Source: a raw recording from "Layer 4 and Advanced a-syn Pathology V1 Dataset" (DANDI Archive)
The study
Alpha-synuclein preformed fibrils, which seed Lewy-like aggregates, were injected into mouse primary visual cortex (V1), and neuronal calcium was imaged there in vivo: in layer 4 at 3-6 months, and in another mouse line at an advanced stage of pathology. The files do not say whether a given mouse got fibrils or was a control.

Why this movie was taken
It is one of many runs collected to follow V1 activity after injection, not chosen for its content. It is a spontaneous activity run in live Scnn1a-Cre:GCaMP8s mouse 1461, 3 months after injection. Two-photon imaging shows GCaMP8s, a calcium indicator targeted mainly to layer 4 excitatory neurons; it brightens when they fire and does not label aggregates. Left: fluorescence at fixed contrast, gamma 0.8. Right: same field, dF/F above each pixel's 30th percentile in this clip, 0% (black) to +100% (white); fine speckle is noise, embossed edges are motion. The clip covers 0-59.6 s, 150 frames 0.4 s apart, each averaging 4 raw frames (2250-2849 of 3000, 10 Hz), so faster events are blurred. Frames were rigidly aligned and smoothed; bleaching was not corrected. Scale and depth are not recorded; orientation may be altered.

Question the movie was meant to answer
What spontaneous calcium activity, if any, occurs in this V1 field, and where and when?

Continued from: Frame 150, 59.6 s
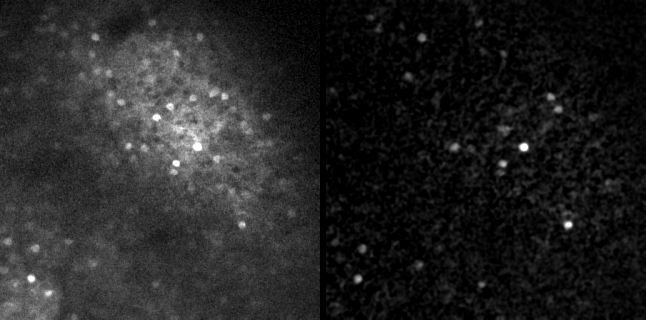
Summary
Layer 4 excitatory neurons normally relay thalamic visual input within cortex. When they spike, calcium enters, GCaMP8s brightens, and the signal fades as calcium is cleared. Throughout this minute, scattered neurons in the large patch, the corner patch and the sparse zone were active in overlapping, mostly staggered episodes. The inner-edge neuron stayed high from about 0.8 s for several seconds, briefly rose again at 14 s, and formed another plateau from 54.4 s, probably through repeated spiking. Around 15 s the resting tissue pattern changed and did not fully return, as if the cortex had moved along the optical axis, so the active cells before and after cannot be compared directly. Later, a central soma fired short bursts (24.4, 28.8 and 46.0 s), and two far-side neurons stayed raised for much of 27-38 s. Activity then included a sparse-zone pair (34.8 s), a soma beside the corner patch (40.0 s and again from 48.4 s), and two bright inner-side neighbours (54-59.6 s). Diffuse neuropil signal also rose locally (37.6-41.6 s). A weak field-wide signal fluctuated, perhaps from neuropil or focus shifts.

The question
Partly answered. Spontaneous calcium activity is clear: single somata rise strongly over baseline in every part of the field, throughout the clip. The clearest onsets are at 0.8, 5.6, 18.0, 24.4, 34.4, 40.0, 48.4 and 54.4 s, and several cells recur, notably the inner-edge, central and corner-side neurons. Small groups sometimes overlapped, most broadly around 41.6 s, but no clear population-wide event appeared. The change of active set near 15 s is not evidence of network switching: most cells active before it, such as the isolated neuron and the flank cells, never rise strongly again, and most later cells were quiet before it, as a lasting change of imaging plane would produce. A smaller change near 47 s calls for the same caution. Because baselines span these changes, weak lasting rises may be partly focus. Motion and clipping at +100% limit exact durations, and frame averaging hides spike timing and fast synchrony. One mouse of unknown treatment cannot show a fibril effect.

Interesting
1. The inner-edge neuron held multi-second plateaus, while the central neuron gave mostly brief bursts. GCaMP8s reaches half its single-spike response in under 5 ms in V1 (PMC10060165), so sensor speed alone does not explain the plateaus. Different input or excitability, or altered calcium handling, could. The difference is fairly certain, because the inner-edge cell plateaued on both sides of the 15 s change; its cause is unknown. Cell-attached recording during imaging, compared between fibril-injected and control mice with aggregates mapped afterwards, would test this.

2. The two sparse-zone neurons became active together at 34.8 s, and the same pair did so again by 53.2 s. They may share input or be connected, although their courses differed in detail. Confidence is low with two episodes. Correlations across the full run against time-shifted data, with focus tracked, then paired recordings, would test it.

3. Thin processes rose with some bursts (24.4, 34.4, 41.6, 46.0 s) but not clearly with the central cell's 28.8 s burst. Dendritic invasion may depend on burst strength, or focus may hide processes. Confidence is moderate that they are dendrites and low that invasion varies. Fast volumetric imaging of sparsely labelled cells would separate these.

